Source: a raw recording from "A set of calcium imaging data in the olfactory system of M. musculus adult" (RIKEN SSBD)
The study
In vivo two-photon GCaMP imaging of the adult mouse olfactory system (sensory neurons, their axon terminals, mitral/tufted cells), comparing activity during nasal airflow and during odors at several dilutions.

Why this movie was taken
It is one recording of a series pairing benzaldehyde/ethyl hexanoate mixtures with continuous or periodic airflow. Here the label reads 'BZehx' 1:10000 (proportions unknown) with continuous airflow instead of sniff pulses; the odor itself may be pulsed. Odor, dilution and airflow are inferred from labels. The tissue is olfactory bulb, inferred to be mitral/tufted cell dendrites in glomeruli; GCaMP variant not recorded. Both panels show the same 509 x 24 µm strip (0.66 µm per pixel, enlarged 3x). Top: gray fluorescence, lightly smoothed. Bottom: dF/F against the 41-46 s mean, 4 µm blur: black no change, red +30%, yellow +80%, white +150% or more, blue -25%, cyan -50%. The 188 frames, 0.106 s apart, each average 3 scans and cover 41.0-60.8 s of a 315 s recording. Stimulus times are not recorded; the first of six odor presentations is inferred to start at about 48 s, from other sampled trials. Motion and bleaching are uncorrected; detector offset is not subtracted.

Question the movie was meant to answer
Does fluorescence in the strip change around the presumed odor presentation under continuous airflow, and if so where, when and in which direction?

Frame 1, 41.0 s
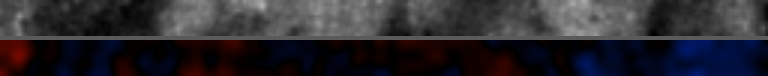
The tissue is a thin transect through the mouse olfactory bulb's glomerular layer, where sensory axons that each express the same odorant receptor converge on one glomerulus and release glutamate onto the apical dendritic tufts of mitral and tufted cells. Periglomerular and short-axon cells surround these tufts and inhibit them, so a glomerulus can be either excited or suppressed. GCaMP, presumably in the mitral/tufted dendrites, brightens when depolarization and spikes let calcium in, and dims if tonic firing falls. The labelled patches, several tens of micrometres or more across and split by darker gaps, fit neighbouring glomeruli, with the gaps probably holding unlabelled periglomerular somata or vessels.

Sniffing normally delivers odor in pulses, and airflow alone can drive sensory neurons mechanically. Continuous flow removes that rhythm, so the experiment asks what a dilute benzaldehyde/ethyl hexanoate mixture does to the circuit without it.

About 7 s before the presumed odor, the glomeruli appear to be at rest: most sit near their reference level. The glomerulus at one end is modestly below it and a small spot at the opposite end modestly above. This may be ongoing activity, though slight tissue movement or noise could produce the same pattern, and dim tissue exaggerates fractional change.

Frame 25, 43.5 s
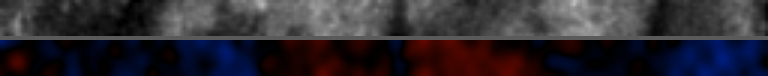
The glomeruli show no sustained change, as expected before odor. What continues is a weak baseline flicker, with individual glomeruli drifting modestly above or below reference and reversing within about a second. The brightest glomerulus, for example, dips around 42 s, rises at 43.1 s and is near reference again at 43.5 s, when its dimmer neighbor is slightly raised. The end glomerulus that was low at 41.0 s rose, then fell again, so that early offset was part of this flicker.

Some swings fill much of a labelled patch and fade near its edges, which hints at shared activity. In other work, external tufted cells burst spontaneously and gap junctions plus glutamate spillover synchronize tufts within a glomerulus; that could be happening here. Neighbors often disagree in sign, which argues against a strip-wide brightness shift, though local motion and noise remain possible. An odor response would need to outlast or exceed these swings.

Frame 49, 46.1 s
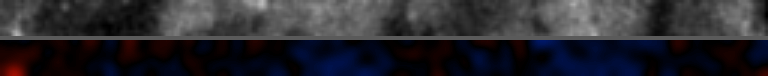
The glomeruli remain at rest, with the same weak flicker and no lasting rise or fall. The swings are now sometimes shared: near 44.0 s most glomeruli dip together while the end glomerulus rises, and by 44.4 s several central ones are raised while that end one is low. By 46.1 s most tissue is close to reference, with the two brightest glomeruli slightly below it. This weakens my earlier argument from disagreeing neighbors, because part of the flicker spans several glomeruli and the gaps between them.

Such sharing could come from a common drive, such as airflow-sensitive sensory input or short-axon cells linking glomeruli. However, reversal within about 0.4 s is quick for many GCaMP variants, so pulse- or breathing-related tissue movement is at least as likely. The small spot at the opposite end is the most raised, but it lies at the strip's edge, where a slight shift could bring a bright process into view. Nothing here looks like odor onset.

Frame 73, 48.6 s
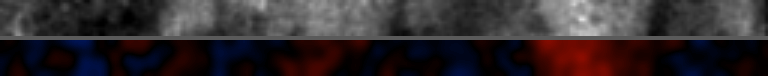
The brightest glomerulus rises again, but so far this looks like its ordinary flicker, not a clear odor response. It was about 8% below reference at 47.7 s, near it at 48.2–48.4 s, about 6% above at 48.5 s and about 11% above at 48.6 s. That exceeds its rise at 46.5 s but not its largest earlier swing, about +13% near 42.4 s. The rise fills the patch and largely stops at its borders, and most neighbors stay near reference, apart from a weak, patchy rise in the broad central glomerulus. A spontaneous burst shared by one set of mitral/tufted tufts could produce this, as could the first glutamate from one receptor's converging axons, since the presumed onset is near 48 s, or slight tissue movement.

Before this the flicker simply continued: several glomeruli rose together at 46.5 s, and one left-of-center patch among them then fell, recovered by 47.8 s and dipped again.

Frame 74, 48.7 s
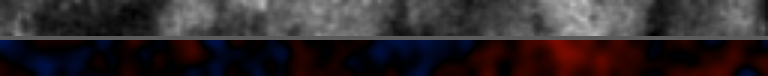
The glomeruli have not visibly changed state: the brightest one stays raised for a third sample but is already easing, from about +11% to +8%, with its far flank weakest. Its dimmer neighbor and the end glomerulus beyond the dark gap are only about 1 to 3% above reference, mainly beside the bright patch, which is less than their own resting flicker. The central glomerulus has lost its slight rise, and tissue beside it is marginally low, too little to suggest lateral inhibition.

A rise that is fading while no other glomerulus joins in fits a spontaneous tuft burst or slight tissue movement better than the start of a shared sensory volley. It cannot rule out odor reaching one receptor first, because each component of the mixture can activate different receptors whose sensory axons need not start firing together.

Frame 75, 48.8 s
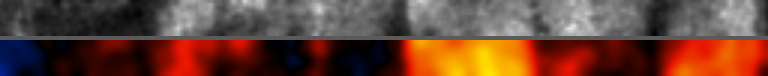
Mitral/tufted tufts in at least two glomeruli have switched on abruptly, the first change here clearly beyond the flicker. Within one 0.1 s sample, the dimmer neighbor of the brightest glomerulus goes from near reference to roughly +50 to +75% across its whole patch, and the end glomerulus rises to about +40%. A narrower patch left of center gains about 20 to 30%. Such a fast, patch-wide rise suggests a near-synchronous burst of calcium entry, probably as sensory axons release glutamate together and external tufted cells amplify it.

The sharp borders, with the dark gaps still in place, argue against tissue movement. Near-simultaneous onset close to the presumed time fits odor arrival, though a shared airflow-driven or spontaneous burst is not excluded.

The brightest glomerulus has risen only a little, to about +13% overall and near +20% on the flank facing the first responder. It is at the top of its flicker range, so its slow rise since 48.5 s cannot yet be separated from flicker. The central glomerulus is unchanged apart from one narrow strip within it, so recruitment is selective at this moment. No clear suppression accompanies it.

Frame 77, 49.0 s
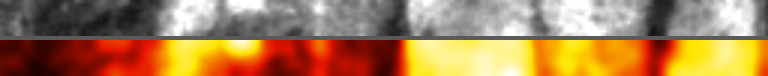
The response is strengthening and spreading to more glomeruli, which makes a brief spontaneous burst less likely. The first glomerulus to switch on now exceeds +100% across its patch, although its rise is already slowing, and the end glomerulus has reached roughly +80 to +100%. Left of center, a patch and the small bright spot beside it have climbed steeply, to about +80% and +100%.

The brightest glomerulus joins about 0.1 s late, reaching +40% at 48.9 s and roughly +60 to +80% at 49.0 s. This stagger probably reflects receptors of differing sensitivity, whose sensory axons reach effective firing at different times, though indicator kinetics could contribute.

The central glomerulus lags, up only about 10 to 30%, so recruitment is broad but graded. The dim far end, just below reference before, is now slightly above it. A weak rise also appears in the gaps and may be out-of-focus neuropil. No suppression is visible.

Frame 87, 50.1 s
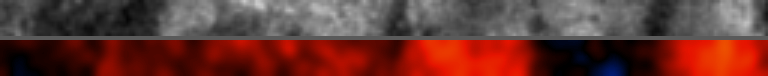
The glomeruli respond in two waves rather than one plateau. The first responder peaks near +115% at 49.0 s, eases to about +70% at 49.4 s, recovers to nearly the same height at 49.7 s, then drops to about +30% by 50.1 s. The end glomerulus follows the same course. The left-of-center patches and the brightest glomerulus reach their trough about 0.1 s later and the central glomerulus later still, peaking near 49.8 s, so the recruitment order of the first wave roughly repeats. The brightest glomerulus also rebounds strongly, from about +26 to +58%, but then falls fastest and is the first to return to reference.

A repeat in similar order about 0.65 s later suggests a second volley of sensory input, perhaps from pulsed odor or residual breathing. Recurrent external tufted bursting is an alternative. Most glomeruli regain about 85 to 100% of their first peak and the central one slightly exceeds it, so receptor adaptation or presynaptic inhibition of sensory axons can have weakened the second volley only slightly.

Borders stay fixed while calcium signals fall within 0.1–0.3 s, so I was wrong to treat fast reversals as favoring movement. The dim far end dips slightly below reference between waves and recovers, too weak to call suppression.

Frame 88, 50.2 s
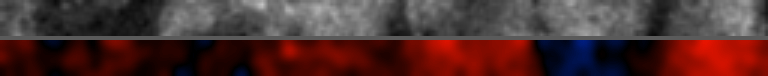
The second wave is dying away unevenly across glomeruli, as expected if mitral/tufted tufts are losing excitatory drive and clearing calcium. The first responder falls from about +30 to +17% and the end glomerulus from about +33 to +23%, while the left-of-center patches drop close to reference. The central glomerulus keeps a weak, patchy elevation near +10%.

The brightest glomerulus, between the two still-elevated ones, has gone from reference to about 3% below it, and 5 to 8% below on the flank nearer the first responder. It decayed fastest after a strong second peak, so it may be starting to undershoot: tonic firing could fall because sensory input drops, through periglomerular or short-axon GABA release, or in a pause after its own burst. Because it is low while neighbors stay raised, a strip-wide brightness loss is unlikely. Still, it is one sample and smaller than the pre-odor flicker, so suppression remains a guess unless it deepens or lasts.

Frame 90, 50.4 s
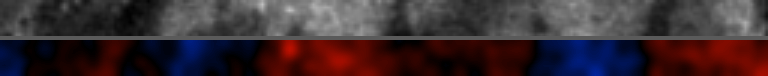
The second wave has nearly ended in the first responder, while the brightest glomerulus keeps sinking below baseline, which makes a real undershoot somewhat more likely. Its dip has deepened over three samples to about 8% and now fills almost the whole patch, so single-sample noise is a poor explanation. A second patch, left of center, has also slipped about 5% below. Reduced tonic firing after the burst, through weaker sensory input or periglomerular or short-axon inhibition, would fit, but the dips remain within flicker size and too brief to call suppression.

Decay now separates the two glomeruli that had been falling together: the first responder drops to about +9% within 0.1 s and then to +4%, whereas the end glomerulus keeps roughly +12%. The central glomerulus stops decaying at about +8% and rises slightly again to about +13%. Its late recruitment and persistence suggest slower or longer-lasting receptor input, or weaker local inhibition. These differing courses argue against a strip-wide brightness change.

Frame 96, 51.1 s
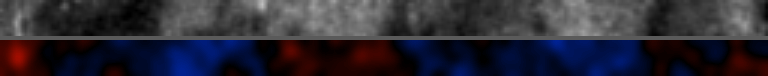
Most mitral/tufted tufts have finished their second wave, while the central glomerulus stays active longer and then also declines. Its patch strengthens to just under +20% by 50.7 s, with a small bright spot on its flank reaching perhaps +35 to +40%, and weakens to roughly +4% by 51.1 s. This renewed calcium entry, largely confined to one glomerulus, fits a late tuft burst or lingering receptor input. The spot could be an external tufted or periglomerular cell, or a thick dendrite.

The end glomerulus falls to near baseline by 50.6 s, so its slower decay was only a brief lag. The brightest glomerulus remains about 5 to 10% low throughout, joined by the left-of-center patch, about 10% low by the end, and more weakly by the first responder. Lost tonic firing, through inhibition, weaker input or a post-burst pause, is now more plausible, though bleaching or shared baseline fluctuation could contribute. The far-end spot's rise to about +20% is ambiguous, since it fluctuated before odor.

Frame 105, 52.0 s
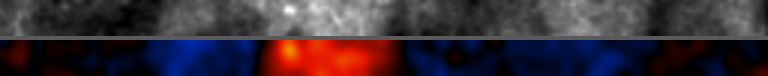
The central glomerulus is bursting alone: its mitral/tufted tufts take in calcium again while the other glomeruli stay near or below reference. It rises briefly to about +12% at 51.4 s, subsides, creeps up from 51.7 s, then by 52.0 s jumps to roughly +20 to +40% across its patch. The flank spot rises with it to near +60%, so it is probably a process or cell driven with this glomerulus.

With its earlier rise near 50.7 s, these three peaks come about 0.65 s apart, close to the spacing of the two odor waves. External tufted cells burst spontaneously, though at about 2.6 Hz in slices, somewhat faster than this [PMC5776129], and could be synchronizing the tufts; repeated or lingering receptor input is an alternative. The confinement argues against movement.

The brightest glomerulus briefly returns to reference at 51.2 s, along with most others, before slipping about 5 to 10% low again, so its undershoot is intermittent. The left-of-center patch stays more consistently low, reaching about 10%, beside the burst; lateral inhibition is possible, but its dip preceded this burst. The far-end spot has lost most of its rise.

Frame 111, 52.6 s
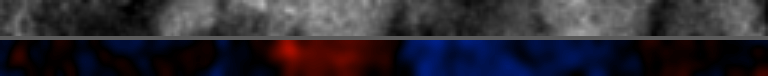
The central glomerulus's solitary burst is ending, probably as its mitral/tufted tufts lose excitatory drive and clear calcium. The patch drops fast, from about +30% to roughly +15% within 0.2–0.3 s, partly recovers to just under +20% at 52.4–52.5 s, then falls to about +9% by 52.6 s. That shoulder suggests brief further calcium entry, but it is close to flicker size and comes only about 0.4 s after the peak, so it does not support the rhythm of about 0.65 s suggested by the preceding peaks.

The flank spot holds near +45 to +50% until 52.4 s, then falls to about +20%. Its slower decay could reflect a soma or thick dendrite clearing calcium slowly, or extra firing.

The left-of-center patch returns to reference as the burst wanes, as release from lateral inhibition would predict. However, the first responder goes from slightly raised to about 7% low over the same decline, and the brightest glomerulus stays low throughout, reaching about 11%. Inhibition from the central glomerulus therefore cannot explain all the dips; baseline fluctuation remains possible.

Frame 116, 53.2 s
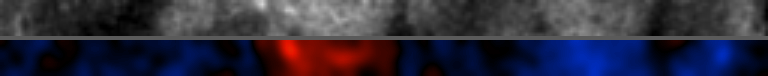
The central glomerulus is reactivating alone: its mitral/tufted tufts sink to about +5% at 52.9 s without quite reaching reference, then climb mainly between 53.0 and 53.1 s to roughly +14% and hold there. The flank spot rises with them to just over +30%, again as if driven together. This peak comes about 1.1 s after the large one at 52.0 s, so the bursting looks irregular. Lingering receptor input with intermittent tuft bursts would fit.

The brightest glomerulus nears reference at 52.8–52.9 s, then falls to about 13% below it as the central burst rises, its deepest dip yet. The end glomerulus also drops, more patchily. Lateral inhibition or a pause in tonic firing is possible. However, the first responder, closer to the burst, recovers toward reference, and the left-of-center patch is lowest near the central minimum and then partly recovers. That reverses the release-from-inhibition pattern I noted there, so any inhibition would have to be selective, and baseline fluctuation remains possible.

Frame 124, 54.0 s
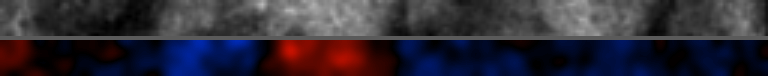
The central glomerulus stays active alone. Its mitral/tufted tufts probably still receive excitatory drive, because calcium fluctuates without settling at baseline. The patch eases to about +10% at 53.3 s, peaks near +20% at 53.5 s with the flank spot near +40%, sinks to roughly +5% by 53.8 s, then regains about +12% by 54.0 s. Prolonged receptor input or self-sustained tuft excitation could maintain it. The individual swings are less informative, because at 53.5 s most other glomeruli also brighten briefly, so that peak contains a shared component, whether common drive or movement.

The brightest glomerulus jumps from its deepest dip to about 5% above reference just as the central one peaks, which weakens lateral inhibition from there as the explanation for that dip, and then settles slightly low. The left-of-center patch ranges from near reference to about 11% low. Over the roughly 3.5 s since the second wave these two glomeruli have averaged about 5 to 6% below reference, lower than any comparable stretch before odor, while the first responder and end glomerulus averaged only 1 to 2% low. A weak, lasting loss of tonic firing in these two is therefore plausible, although its cause is not visible.

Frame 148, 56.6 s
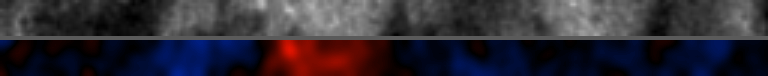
The central glomerulus remains active alone, about eight seconds after the first burst. Its mitral/tufted tufts mostly hold roughly +10 to +20%, strongest near 55.0, 55.7 and 56.4 s, with the flank spot brightest at about +40 to +45% in the same peaks. Between peaks the patch nearly clears, to about +3% at 55.4 s, and then rises again, so slow calcium clearance after one burst is an unlikely explanation and repeated calcium entry is needed. Continued receptor input or self-sustained tuft excitation fits, but without stimulus times neither can be tied to odor being present.

The left-of-center patch rises from about 13% below reference near 54.4–54.6 s to about 8% above at 55.0 s, stays near reference until 55.8 s, then slips low again. It is therefore relieved while its active neighbor is strong, which weakens simple lateral inhibition from that neighbor. The brightest glomerulus does the opposite at several moments, about 5 to 8% raised at 55.3 and 56.0 s, when the central one is weaker, and 7 to 9% low at 54.9–55.1 and 55.6–55.7 s. However, both peaked together at 53.5 s, so selective inhibition remains a guess and these swings are flicker-sized.

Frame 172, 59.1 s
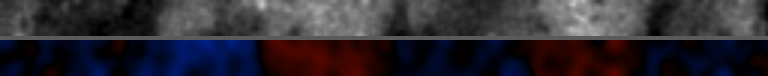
The central glomerulus's prolonged activity is weakening and becoming intermittent. Its mitral/tufted tufts fall to roughly +5% by 57.0 s and almost to baseline at 57.4 s, recover to about +10 to +13% at 57.6–58.5 s, then ease to about +7% by 59.1 s. The flank spot follows, dropping from about +30% to near +10%, returning to +20 to +30%, then blending into the patch. Calcium thus nearly clears before rising again, which fits fading receptor input or tuft self-excitation with occasional bursts better than passive decay. Some of the 57.0 s fall is shared, since most other glomeruli dip together, but at 57.3–57.4 s several are slightly raised while the central one is lowest. The end glomerulus shows this most, swinging from about 10% low to about 10% high within 0.3 s, as large as its swings before odor.

The left-of-center patch rises to about +7% at 58.7 s as the central glomerulus declines, the opposite of its behavior near 55 s, so neither a shared drive nor lateral inhibition describes their relation consistently. It falls back by 59.1 s, while the brightest glomerulus is about 5% raised. These swings are flicker-sized, and none resembles a new odor response.

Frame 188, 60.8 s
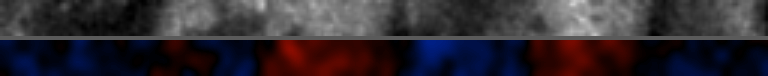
The central glomerulus is still active, about 12 s after the first burst, but only intermittently. Its mitral/tufted tufts ease to about +3% at 59.4 s, climb to roughly +18% by 59.8 s with the flank spot near +40%, sink to about +5% by 60.5 s and regain about +8%. Averaged over the last few seconds the patch is still near +9%, down from about +13% soon after the first burst, so its activity is fading slowly without having ended. Renewed calcium entry confined to this glomerulus still fits intermittent tuft bursting or lingering receptor input.

The left-of-center patch flips between about +10% and 8% low within 0.2–0.7 s, too fast and reversible to be a new response, and its average is back near reference, as is that of the brightest glomerulus. The first responder is repeatedly 5 to 9% low from 59.6 s, yet only about 3% low at the central peak, which argues against simple lateral inhibition from there.

Overall, the presumed odor period brought brief excitation in several glomeruli, prolonged excitation in one, and afterwards a weak dip of several seconds in two others that has largely recovered. The recovery argues against bleaching, but continuous airflow's own contribution cannot be separated here.

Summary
In each olfactory bulb glomerulus, sensory axons expressing one receptor excite mitral/tufted tufts, while local interneurons adjust that drive. GCaMP, presumably in those tufts, reports calcium entry. From 41.0 to 48.7 s the glomeruli only flickered around baseline, by up to about 13%. The brightest glomerulus's rise at 48.5–48.7 s stayed within that range.

At 48.8 s its dimmer neighbor and the end glomerulus switched on within one sample. By 49.0 s they reached roughly +95 to +115%, joined by patches on the far side of the central glomerulus and, about 0.1 s late, by the brightest glomerulus. The central glomerulus lagged. A second, nearly equal wave peaked at 49.7–49.8 s, and most tufts were near or below baseline by 50.4–51.1 s.

The central glomerulus then stayed active largely alone, bursting to about +30% at 52.0 s, nearly clearing at 55.4 and 57.4 s, fading slowly and still about +8% at 60.8 s. Meanwhile the left-of-center and brightest glomeruli averaged about 5 to 6% low for some 4 s before recovering.

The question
Largely yes. Fluorescence clearly rises close to the presumed onset: calcium climbs in several glomeruli from 48.8 s, most strongly at 49.0–49.7 s, far exceeding the earlier flicker. Patch-wide rises bounded by fixed dark gaps argue against movement. The central glomerulus responds late and remains raised on average to the end.

Decreases are small. Single dips match the pre-odor flicker, but the several-second averages of the left-of-center and brightest glomeruli fall below any comparable pre-odor stretch, and both also dip in three other recordings of this strip. A weak post-response decrease is therefore likely; inhibition as its cause is not shown. One trial without stimulus times or an air-only control cannot assign the rise to either mixture component or fully exclude airflow, although airflow alone produced no such rise before 48.8 s.

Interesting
1. The central glomerulus outlasts the others by about 10 s. The same mixture label with periodic airflow gives the same persistence, there peaking about every 0.6 s with each artificial sniff, whereas the two 'EHXbz' recordings show almost none. This favors lingering receptor input over self-sustained tuft excitation and ties the persistence to the odor mixture, though those are single trials. Imaging sensory terminals and tufts together, with odor concentration recorded, would test it.

2. Two waves, about 0.65 s apart, recruit glomeruli in roughly similar order. They recur in all four recordings, with or without sniff pulses, and no such rhythm precedes odor here. Pulsed delivery could explain this, as could residual breathing or tufted-cell bursting. I am confident of the waves, less of their order. Repeated trials with valve timing and respiration recorded, then local glutamate-receptor block, would separate these.

3. Two glomeruli dip weakly for seconds after their burst, without a consistent relation to central activity. Besides interneuron inhibition or a post-burst pause, reduced sensory drive is possible: in other work, suppressed mitral/tufted calcium was nearly always accompanied by suppressed glutamate input [PMC8059884]. The first responder dips deeply only in the periodic-airflow recordings, so airflow may set how much tonic drive can be lost. Imaging glutamate and calcium together over repeated trials, then blocking GABA receptors locally, would test this.

